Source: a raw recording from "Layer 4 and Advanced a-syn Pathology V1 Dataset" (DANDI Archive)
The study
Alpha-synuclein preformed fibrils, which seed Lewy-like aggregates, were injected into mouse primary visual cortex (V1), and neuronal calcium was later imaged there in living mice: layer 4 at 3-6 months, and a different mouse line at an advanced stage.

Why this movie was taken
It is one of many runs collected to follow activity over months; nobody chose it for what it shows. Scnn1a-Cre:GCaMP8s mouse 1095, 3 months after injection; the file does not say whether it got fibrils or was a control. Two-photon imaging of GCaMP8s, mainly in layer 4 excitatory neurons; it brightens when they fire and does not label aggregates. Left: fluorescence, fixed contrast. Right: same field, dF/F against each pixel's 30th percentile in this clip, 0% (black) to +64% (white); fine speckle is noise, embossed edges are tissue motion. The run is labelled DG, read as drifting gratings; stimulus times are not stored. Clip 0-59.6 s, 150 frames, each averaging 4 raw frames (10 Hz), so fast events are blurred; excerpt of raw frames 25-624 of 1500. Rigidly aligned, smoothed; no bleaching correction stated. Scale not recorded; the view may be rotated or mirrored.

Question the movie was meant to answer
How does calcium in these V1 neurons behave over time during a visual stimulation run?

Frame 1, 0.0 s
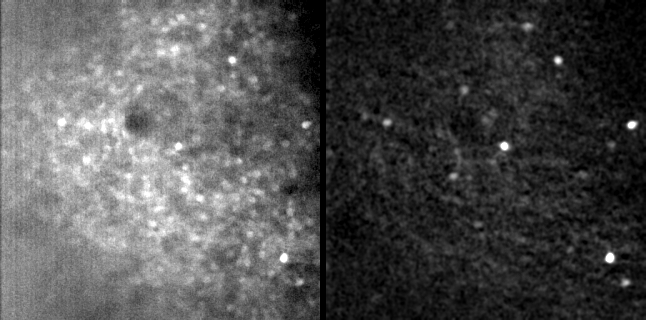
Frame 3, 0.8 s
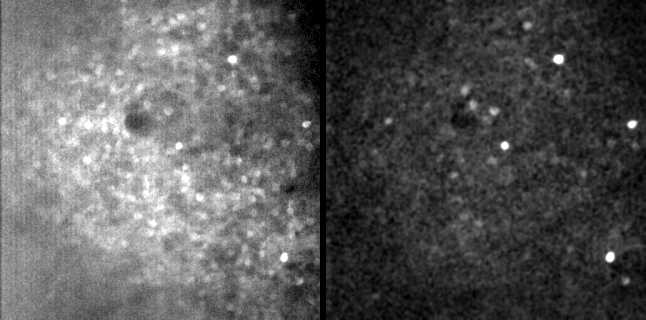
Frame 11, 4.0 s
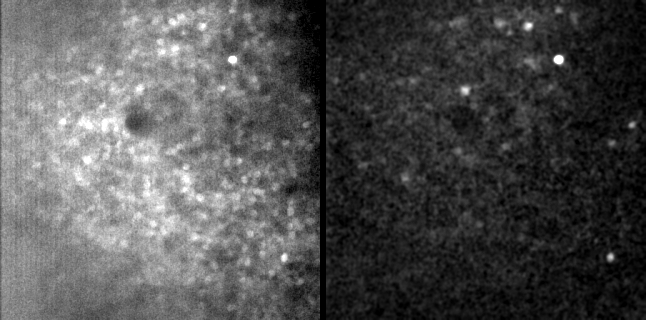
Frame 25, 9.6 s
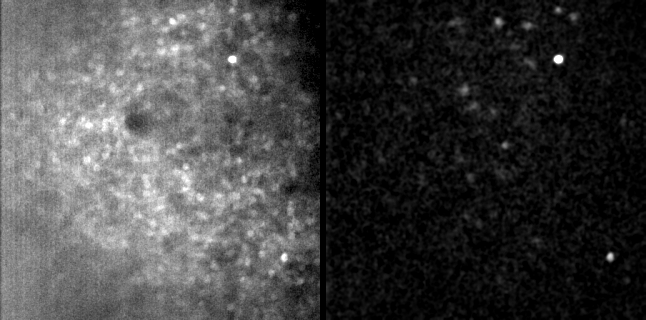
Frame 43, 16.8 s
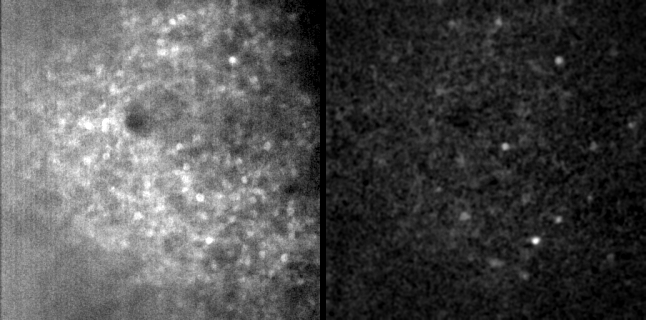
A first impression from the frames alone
The same scattered group of neurons is active at the start and again about 24-28 s later. Seen: at 0-0.8 s the upper neuron, far-edge cell and lower-corner cell are strongly active and the corner partner weakly so. Between 24.0 and 28.8 s the same four sites return: the far-edge cell at 24.0-24.4 s, the upper neuron from 24.4 s, the lower-corner cell by 27.2 s and the corner partner by 28.8 s. The upper neuron flashes once more at 53.6 s, roughly the same delay again, but the rest of the group does not clearly rejoin. The notes treat these as separate events. Inference: a repeated stimulus condition or a recurring spontaneous ensemble could bring back cells that are far apart. Two recurrences, seen in different order, could be chance.

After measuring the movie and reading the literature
Four neurons' shared return is not demonstrated
Four bright visual-cortex neurons active at the start of this movie do light up again some 20-30 seconds later, but one after another rather than together, and one minute of recording does not show that they form a recurring group or follow a repeated stimulus.

The stimulus order, the animal's behaviour and the full recording are unavailable, so the cause of these events cannot be tested. What can be tested is whether four scattered layer 4 neurons, active as the movie opens, return as a group 24-28 s later.

All four do return. Motion-checked, background-subtracted traces show a second bout at each site, and crops show cell bodies brightening in place. They do not return together. The far-edge cell starts near 19 s and peaks at 23.2 s; the upper and lower-corner cells overlap and peak at 26.4 and 26.8 s; the partner peaks at 28.8 s, after the far-edge cell has fallen below half maximum. The upper neuron had been on for 21 s and off for about 3 s; the partner flickered in between. No single delay describes the group. The flash at 53.6 s is a one-frame peak in one cell.

The field was busy and then quiet: 34-55 of 99 sites active in the first 12 s, 3-12 after 32 s. Early cells therefore correlate over the clip (r 0.63 for these four), but between 10 and 31 s the four do not (r -0.13, p=0.80). That test is strong for stagger up to about a second and weak, 31-47%, at the several-second stagger seen here.

Evidence against my reading is real but unstable. With one site list, 18 of 34 start-active cells had a new peak at 18-32 s against 38 of 65 others. With another, the strongest start-active cells did so at 22-29 s in 13 of 15 cases against 26 of 56 (matched p=0.01). Most signal-matched comparisons are null, and a similar excess at 16-22 s shows no special 25 s delay. In four of five other movies start-active cells returned less often than others.

A repeated grating is possible but unsupported. Three of five grating-labelled movies show a 4.0 s comb, which I infer is the trial clock; this one shows none, and the second bouts outlast such a trial. A frame jump at 24.4 s and falling static contrast leave room for arousal or a small focus change. Four-frame averaging cannot create bouts of several seconds; the dF/F panel's baseline and clipping were avoided or noted, though the left panel also saturates. The 60 s excerpt does permit a single coincidence to look like a pattern.

The nearest paper opened, PMC8376248, documents recurring ensembles in mouse V1 with shift-based nulls. This group does not meet such a test, and nothing new is left to claim.

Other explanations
1. Loosely recurring spontaneous group or sequence, about 10%. For: 4/4 cells return; excess return of the strongest start-active cells under some definitions. Against: no within-epoch coactivity, not specific to one delay, most matched tests null.
2. Repeated stimulus condition, about 8%. For: 3 of 5 grating-labelled movies, main included in the 5, carry a 4.0 s comb in cell identity (other6 p=0.02, other2 and other3 p<1/300, corrected over periods); the one spontaneous run does not (p=0.71 at 4.0 s). I infer a trial clock; 28 s would be a multiple, and other6, same mouse, has its top lag at 28.0 s (z=3.1, below the corrected line). Against: not detected in main (best period p=0.79; 4.0 s p=0.07), and the second bouts span about 5-9 s, longer than such a trial.
3. Motion or focus as main cause, about 4%. For: frame jump at 24.4 s coincides with the upper cell's sharp rise; static contrast fell from 1.11 to about 1.00 in 20-24 s and median static fluorescence from 1369 to about 1206 over the clip. Against: staggered single-cell rises, far-edge starting 5 s earlier; quiet structure correlation 0.976 or more.
4. Arousal or locomotion recruiting cells around 24.4 s, about 6%: untested, no behaviour stored.

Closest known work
Nearest: PMC8376248 (opened, passages read): recurring coactive ensembles in mouse V1 layer 2/3, spontaneous and grating-evoked, tested with circular-shift surrogates. Same: two-photon V1 imaging and that kind of null. Differs: layer 2/3, sessions over weeks, single-frame coactivity. Nothing is left as new here: a layer 4 version would be a new case, but it is not demonstrated.
PMC8643497 (opened, passages): striatal fibril seeding, S1 layer 2/3; pairwise correlation raised during whisking, unchanged when stationary. Differs: area, layer, seeding site, age; mouse 1095's injection is unknown.
PMC5030095 (opened, passages): locomotion responses in V1 layers 2/3 and 4; relevant to the state rival, untestable here.
PMC7318612 (abstract opening only): z-motion artefacts; relevant to the focus rival.

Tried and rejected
Whole-clip circular-shift test (p=0.0002): driven by the common decline, gone at 10-31 s. My first statement that start-active cells return at exactly base rate: narrowed, because another ROI set gave 12/16 v 27/55 at 22-29 s (SNR-matched p=0.10) and the strongest cells 13/15 v 26/56. A 28 s stimulus cycle suggested by uncorrected lag similarity in three runs of this mouse: not significant after correction. One-draw positive control for the synchrony test: replaced by 300 draws per jitter. Matching cells across movies: r 0.19-0.33 against 1.02 in the control, not reliable. Cells leaving the plane: quiet structure persists, small focus change possible.

